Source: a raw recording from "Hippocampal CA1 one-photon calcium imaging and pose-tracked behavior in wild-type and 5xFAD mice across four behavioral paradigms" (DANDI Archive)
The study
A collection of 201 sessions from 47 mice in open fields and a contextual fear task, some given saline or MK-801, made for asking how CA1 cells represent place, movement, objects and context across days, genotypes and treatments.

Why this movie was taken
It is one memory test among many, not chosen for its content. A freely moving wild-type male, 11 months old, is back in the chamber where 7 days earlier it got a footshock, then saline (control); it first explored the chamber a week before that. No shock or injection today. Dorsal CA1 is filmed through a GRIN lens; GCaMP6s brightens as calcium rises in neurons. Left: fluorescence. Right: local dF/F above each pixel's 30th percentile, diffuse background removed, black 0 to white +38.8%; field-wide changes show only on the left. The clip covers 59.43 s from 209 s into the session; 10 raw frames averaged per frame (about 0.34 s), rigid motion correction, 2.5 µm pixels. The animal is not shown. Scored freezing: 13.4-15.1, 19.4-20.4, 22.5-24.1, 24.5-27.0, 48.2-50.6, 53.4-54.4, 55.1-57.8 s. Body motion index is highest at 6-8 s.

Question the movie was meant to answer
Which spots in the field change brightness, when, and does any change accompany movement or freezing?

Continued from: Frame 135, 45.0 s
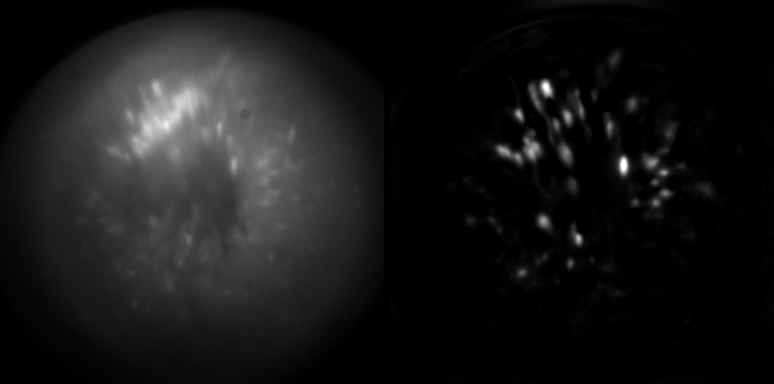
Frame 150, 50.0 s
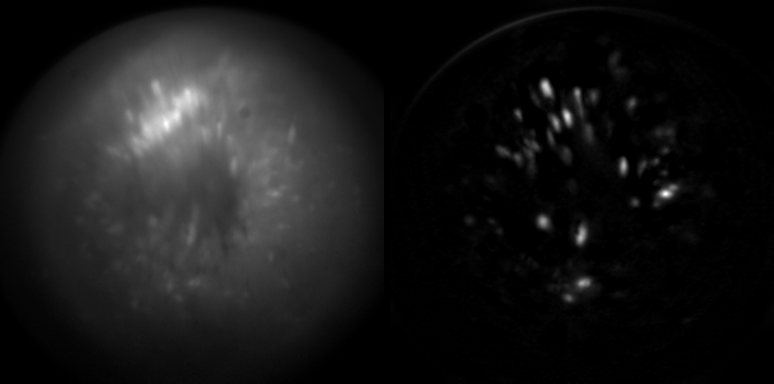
CA1 replaces its fading cells through separate bursts that begin before the new freezing bout (48.2-50.6 s) and continue into it. By 46.7 s, a compact cell in the cluster outward from the inner-border cell climbs to saturation and an elongated neighbour brightens, and the round flank soma across the dim centre fires a third time. The compact cell stays high, probably through further spikes, while the other two dim. A cell at the patch's inner edge joins by 47.7 s and holds. The inner-border cell and flank-cluster lobes lose calcium gradually, fitting GCaMP6s decay.

Just after freezing onset, between 48.3 and 49.0 s, an elongated source deep along the dim centre's border rises steeply, with matching raw signal. It overlaps the compact cell that saturated at 38.6 s and the outer end of the opening row, so the same cell or a close neighbour is firing again. A pair farther toward the rim emerges with it and sharpens by 50.0 s, suggesting shared input or a shared state change. The rim arc also strengthens, so tissue shift may contribute, especially to diffuse haze near the patch. Most active cells show no change at freezing onset, so a link remains unproven.

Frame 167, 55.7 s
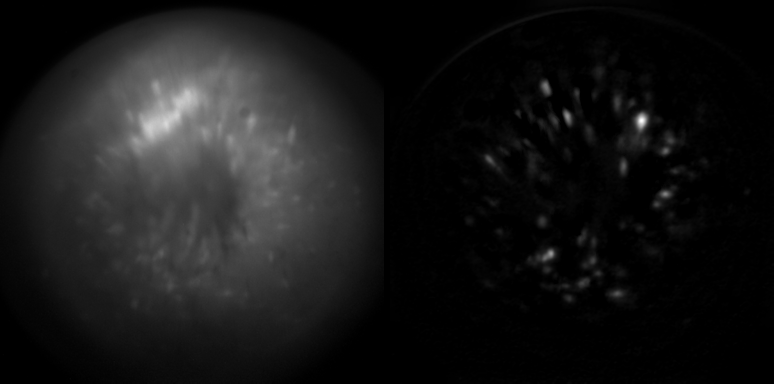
CA1 clears most of the calcium from the previous round while recruiting a few cells separately, then several together around the last freezing onset. The flank soma across the dim centre, the deep elongated source and the pair beyond it dim gradually from 50.0 s, fitting GCaMP6s decay. The inner-border cell and the compact cell outward from it fade more slowly, so occasional spikes may sustain them.

A hazy cell near the fading pair gains calcium slowly from about 51 s, before the 53.4-54.4 s bout. A compact cell rimward of the flank soma starts as that bout begins, peaks at 54.1 s within it, then decays with a half-time of under 3 s, as one short burst would; its neighbours become visible by 55.7 s.

Between 54.7 and 55.7 s, spanning freezing onset at 55.1 s, a cell rimward of the inner-border cell rises to saturation with a matching raw signal, probably through a strong burst. It is the far soma's neighbour that also fired during freezing at about 23 s, but its rise begins before this bout. Small border cells and a flank streak brighten too, suggesting shared input, but the patch's changed raw texture means focal shift may exaggerate this synchrony.

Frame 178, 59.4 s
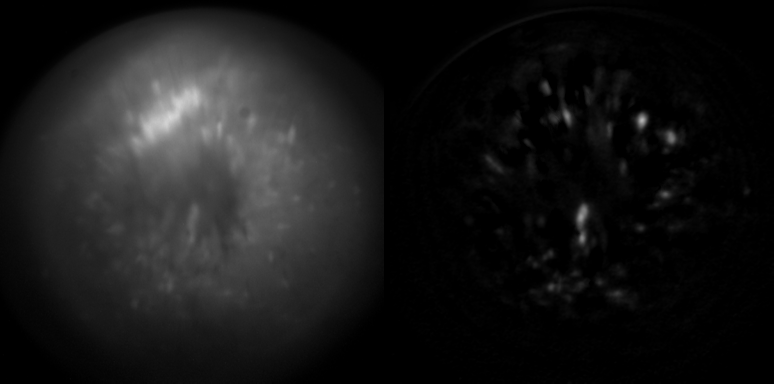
CA1 mostly clears calcium through the last freezing bout (55.1-57.8 s), then two elongated sources at the dim centre's deep border fire together about half a second after it ends. The cell that saturated by 55.7 s stays bright, then dims slowly, as do the compact cell across the centre and its neighbours, fitting GCaMP6s decay. Single recruitments continue meanwhile: a compact border cell brightens by 56.7 s, during freezing, and fades by 58.8 s, while a cell outward from the saturated one emerges at 57.8 s and holds.

Between 58.1 and 58.8 s the pair rises steeply from almost nothing, with a matching raw streak, and the upper source strengthens further by 59.4 s. They lie in the zone of the tight row seen at 0.0 s, well away from the two central sources of the earlier joint activations. The lower one overlaps the source that fired at 49.0 s; the upper one falls between two of the row's cells, about 20 µm from each, so it may be a neighbour rather than a returning cell.

Fluorescence across the field rises about 9% over the same second, as freezing ends and the mouse moves again. Neuropil calcium could cause this, but the rim arc strengthens at 58.8 s, so movement of the tissue may contribute to the late haze.

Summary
CA1 worked through a small, changing set of cells in a familiar, previously shocked context. Cells brightened steeply within about a second, probably in bursts that drove calcium into GCaMP6s, then dimmed with half-times of roughly 1-5 s. Several sources fired repeatedly, including a flank soma three times and a flank-cluster cell twice.

Activity was widest at about 5 s, while the mouse was mobile, then fell through the movement peak (6-8 s) and the first freezing bout to a minimum near 19 s. From 20 to 33 s, small sets of cells fired strongly, some starting during freezing. At 34.2-34.9 and 38.3-39.3 s, scattered sources rose together, then separated into brief and sustained responses. From 41 s clearance dominated, with small recruitments near 45, 48-49 and 55 s. At 58.1-59.4 s a pair fired in the zone of the opening row.

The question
Largely answered for where and when; partly for behaviour. Patch-edge cells, flank clusters, somata around the dim centre and central elongated sources all rise and fall on separate courses.

Activity tended to be higher when the mouse moved more: over 2-s bins, overall dF/F follows the motion index (rank correlation 0.64, or 0.41 after the first 10 s), and field-wide fluorescence does so more loosely (0.51, or 0.22). Two other wild-type mice in the same test show the same direction. Both joint rises fall in mobile spells. The link is not tight: activity falls during the movement peak itself. The cause is unknown, because place changes with movement and field-wide light may include blood flow or optical shift.

Freezing has no clear signature beyond this. New bursts are somewhat rarer in it, but not separably from chance, and cells start and stop inside bouts. The animal's position is unknown and bouts are few.

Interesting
1. About 20 of 115 sources rose within a second, twice, 4 s apart, more than chance alignment predicts; 8 joined both. Both events occurred during mobility, so ripples are a weaker candidate than movement, place or theta-linked synchrony (PMC12517686). I am fairly sure of the events, unsure of the cause. Test: extract cells, align with position, and record local field potential.

2. The opening row's zone fired again at 5, 38, 49 and 58 s. The 5 and 38 s bursts match row cells closely; the final upper source lies about 20 µm from its nearest row cells. These could be place cells on return visits. Residual sideways shift is too small to move one cell onto another, but focus could still vary. Test: align demixed cells with tracked position.

3. Neighbours often took turns, as in the flank cluster (27.2-31.6 s), suggesting that adjacent cells carry different signals. I am fairly sure of the sequence, less sure that sources are single cells. Test: demix sources, or use two-photon imaging, and compare tuning with distance.

